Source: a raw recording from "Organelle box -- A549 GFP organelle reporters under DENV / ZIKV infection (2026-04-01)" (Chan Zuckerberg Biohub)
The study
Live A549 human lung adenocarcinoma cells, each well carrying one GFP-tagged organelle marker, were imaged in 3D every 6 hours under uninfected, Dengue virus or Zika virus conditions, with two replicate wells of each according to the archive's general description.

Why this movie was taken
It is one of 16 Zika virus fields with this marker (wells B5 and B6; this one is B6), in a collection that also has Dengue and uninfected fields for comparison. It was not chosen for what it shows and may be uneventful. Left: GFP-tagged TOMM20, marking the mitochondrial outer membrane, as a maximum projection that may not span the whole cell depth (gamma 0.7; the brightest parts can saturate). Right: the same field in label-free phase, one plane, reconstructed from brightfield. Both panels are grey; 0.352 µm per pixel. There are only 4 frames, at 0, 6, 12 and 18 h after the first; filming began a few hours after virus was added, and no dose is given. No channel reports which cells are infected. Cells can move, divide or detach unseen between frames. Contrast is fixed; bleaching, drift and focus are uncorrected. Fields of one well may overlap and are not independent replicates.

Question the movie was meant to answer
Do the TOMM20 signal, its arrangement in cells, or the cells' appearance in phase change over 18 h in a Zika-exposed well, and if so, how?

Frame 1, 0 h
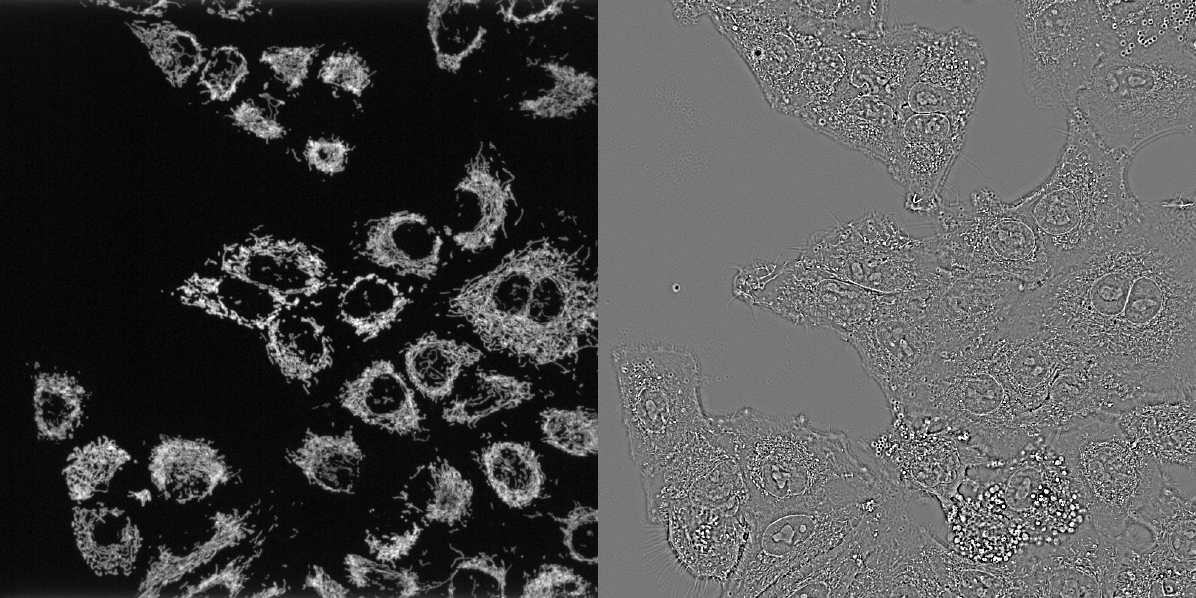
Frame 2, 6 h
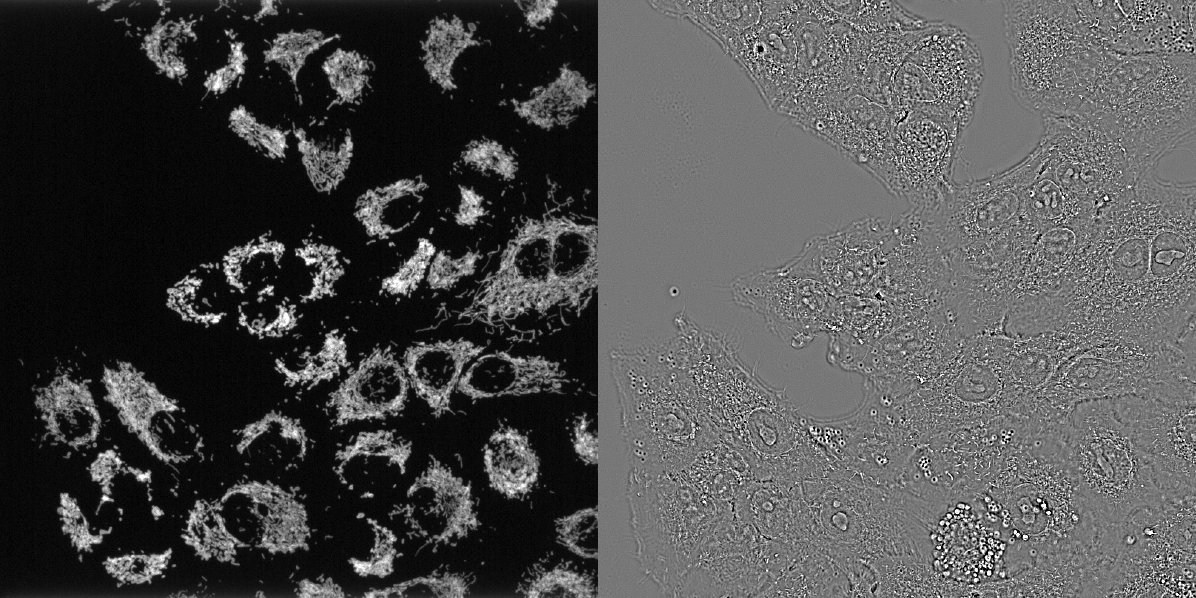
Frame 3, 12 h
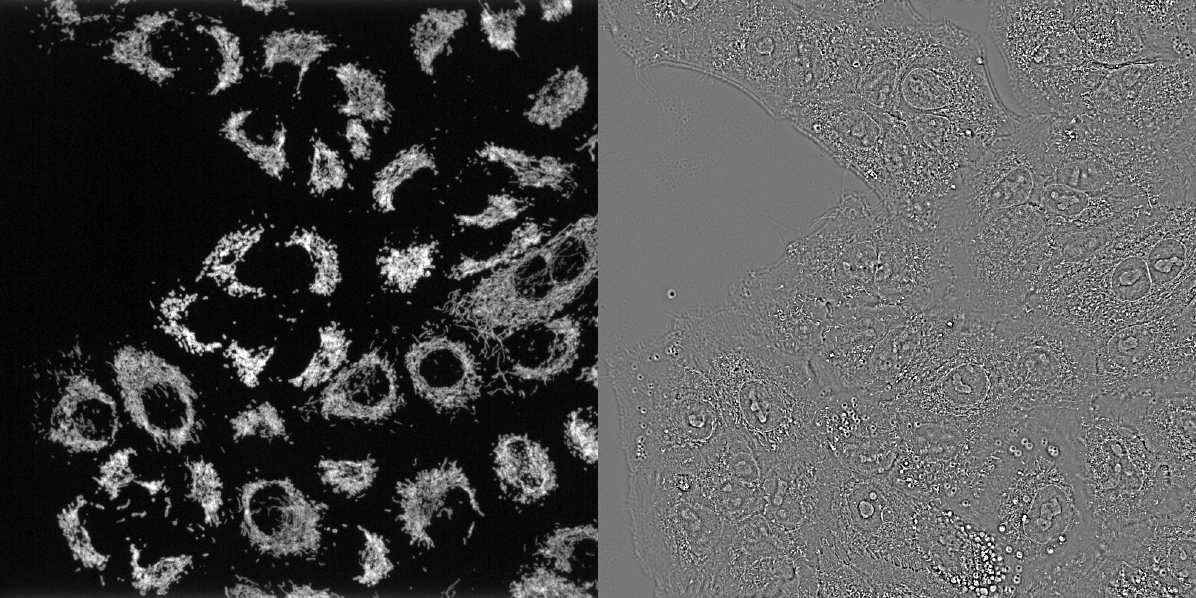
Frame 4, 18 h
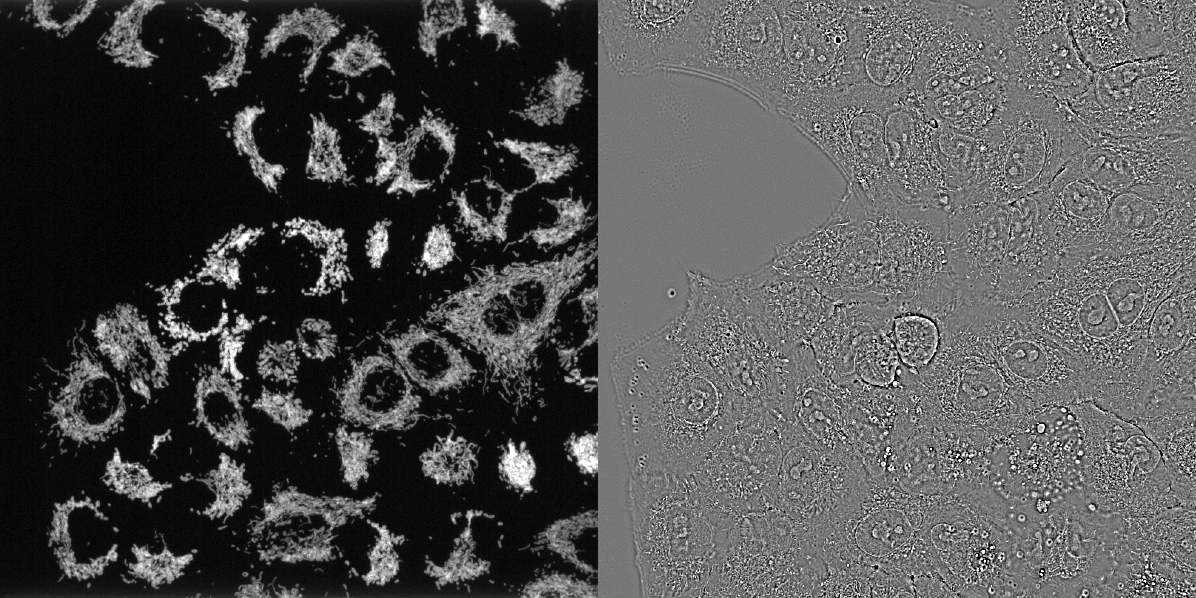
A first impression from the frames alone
Short, thick mitochondria stay confined to one contiguous group of cells for 18 h, as if the shape were inherited or set by tag level. Seen: at 0 h a few adjoining free-edge cells already hold short, thick, bright mitochondria. At 18 h the cells in the same place still do, with a sharp change at contacts with filamentous neighbours. The compact patches beside the group at 12 and 18 h look similarly rod-like, and probable division does not reset the shape. Established: fusion and fission normally remodel such networks within minutes to hours, so persistence implies a maintained cell state. Inference: the candidates are clonal inheritance of the fusion/fission balance, early infection of a neighbouring patch, or an effect of TOMM20-GFP level, because these cells are also among the brightest. The tag-level option would make the contrast a reporter effect and bears on every field with this marker. Short mitochondria at 0 h argue against a new Zika response but cannot exclude an early one.

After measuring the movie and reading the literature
Stubby mitochondria in touching cells, cause untested
About four touching cells have brighter, stubbier mitochondria than their neighbours at all four time points, but similar-looking cells occur in uninfected wells and cells could not be followed between frames, so the movie cannot show whether the shape is inherited, caused by the tag or caused by infection.

The tests that would decide the cause cannot be run on this movie: lineages are lost over 6 h gaps, no channel reports infection, and there is no second mitochondrial label. What can be checked is the shape contrast itself.

By eye it is real. About four touching cells at the free edge carry bright, stubby mitochondria in 4 of 4 frames, while adjoining cells, including the apparently binucleate one, hold thinner filaments. In measurement it is small. Group width exceeds neighbour width in 4 of 4 frames, by 0.03-0.11 µm, but reaches p < 0.05 in only one, with 4 against 4-5 hand-chosen cells. A second width measure finds almost no difference at 0 h and a larger one at 18 h. Length could not be measured reliably. Confinement is not confirmed: patches of comparable width rise from 15 to 49% of this field.

Saturation and brightening do not reproduce the difference, but a 0.8-pixel blur exceeds it, and brightness-matched objects show none. Overlap in the projection and the reduced image size are not excluded.

Similar stubby cells lie beside filamentous ones in 5 of 5 other movies, including 2 of 2 uninfected fields at 0 h. This makes infection unnecessary for the pattern. It does not exclude a contribution: whole-frame width rises in 4 of 4 infected fields and hardly in 2 of 2 uninfected ones, which share a well and start thicker. Nor is this field merely average, since patches both thick and bright are more frequent here than elsewhere (8-16% vs 0-7%).

Tag level is undecided. Total signal per group cell does not exceed the neighbours' range in any frame, but mean intensity is higher by 18 h, and peak brightness tracks width. Thickness could cause the bright peaks instead (inference).

Neighbours do resemble one another weakly across fields, even after removing brightness (p = 0.018). Within this field one width measure clusters at 6 and 12 h and another does not. Shared surroundings or recent sisters could both do this. One cell in another Zika well changes from filaments to short pieces between 6 and 12 h, so a locked state is not universal, but that is a single cell.

The nearest opened paper describes mixed mitochondrial states in untreated MCF-7 cells; the record reports no result. My reading, about 60%, is ordinary variation with some local similarity. Inheritance, tag effect and infection remain untested.

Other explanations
1. Shared lineage with a lasting fusion-fission state (about 8%). Needed test: lineage tracking, which cannot be run. For: contiguity, the group appearance at 4 of 4 frames, weak brightness-corrected neighbour similarity. Against: 1 cell elsewhere changes shape in 6 h; four snapshots also fit a steady average. 
2. TOMM20-GFP level (about 12%). Needed test: independent dye in untagged cells, which cannot be run. For: peak brightness and width correlate (rho 0.21-0.34), matched objects do not differ, and mean intensity is higher in the group by 18 h. Against: total signal per cell is not above the range of neighbours in 4 of 4 frames, and mean intensity at 0 h is similar. A thick mitochondrion could itself give a brighter peak (inference).
3. Zika infection (about 10%). Needed test: viral stain, which cannot be run. For: whole-frame width rises in 4 of 4 infected and hardly in 2 of 2 uninfected fields. Against: the group is already stubby at the first frame, and similar cells occur in 2 of 2 uninfected fields.
4. Blur, projection or display (about 10%). Saturation and brightening do not reach the group value, but 0.8 px blur exceeds it. The rods look separate with dark gaps by eye. Overlap in a maximum projection of a taller cell, and size reduction to 0.352 µm pixels, could widen and brighten objects and are not excluded.

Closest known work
Nearest opened: PMC3260148 (passages). MCF-7 cells in control conditions are highly heterogeneous, with networked, fragmented and swollen states. Same: mixed mitochondrial states without infection. Differs: other cell line and classifier; the passages read give no neighbour or lineage analysis. Left as new: only a description of adjoining stubby A549 cells and weak neighbour similarity of uncertain cause.
PMC7785723 (opened, passages): Zika gives short rods and swollen puncta in neural stem cells and SNB-19 at 24 h. Same: resembling shapes. Differs: mock-controlled with viral stain, later, other cells.
PMC3001896 (opened, passages): mitochondrial mass varies between cells, partly from unequal segregation at division. Same: division as a source of variability. Differs: mass, not shape.
PMC13762018 (opened, passages): TOMM20 abundance and mitochondrial cross-section rise together in HEK293 under prolonged high glucose, depending on medium replacement. Same: more TOMM20 with thicker mitochondria. Differs: endogenous protein, days, population means.
PMC8301041 (abstract opening only): Tom20 gradients within cells form quickly after division. Differs: within-cell.
PMC5762872 and PMC10691360 (abstract openings only): uncoupling or light stress shortens mitochondria; acute treatments.

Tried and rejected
Filled-cell segmentation failed on crescents and field edges. End-density, connected length, autocorrelation width and coherence did not separate regions that differ by eye; length did not reliably score the visibly fragmenting cell, so no length claim is made. All-point FWHM is contaminated by crossings and dim specks, and at matched peak it put the group below the neighbours in 4 of 4 frames. Autocorrelation width clusters in this field in 1 of 4 frames (12 h, p = 0.03). Object width was kept, although 0.8 px blur shifts it more than the biological contrast. Uninfected2_2 frame 2 was excluded for dimness/blur. My first draft claimed a general time drift and no local clustering; checks do not support either, and both were withdrawn. Searches on inherited mitochondrial shape and tag-level artefacts found no direct match.

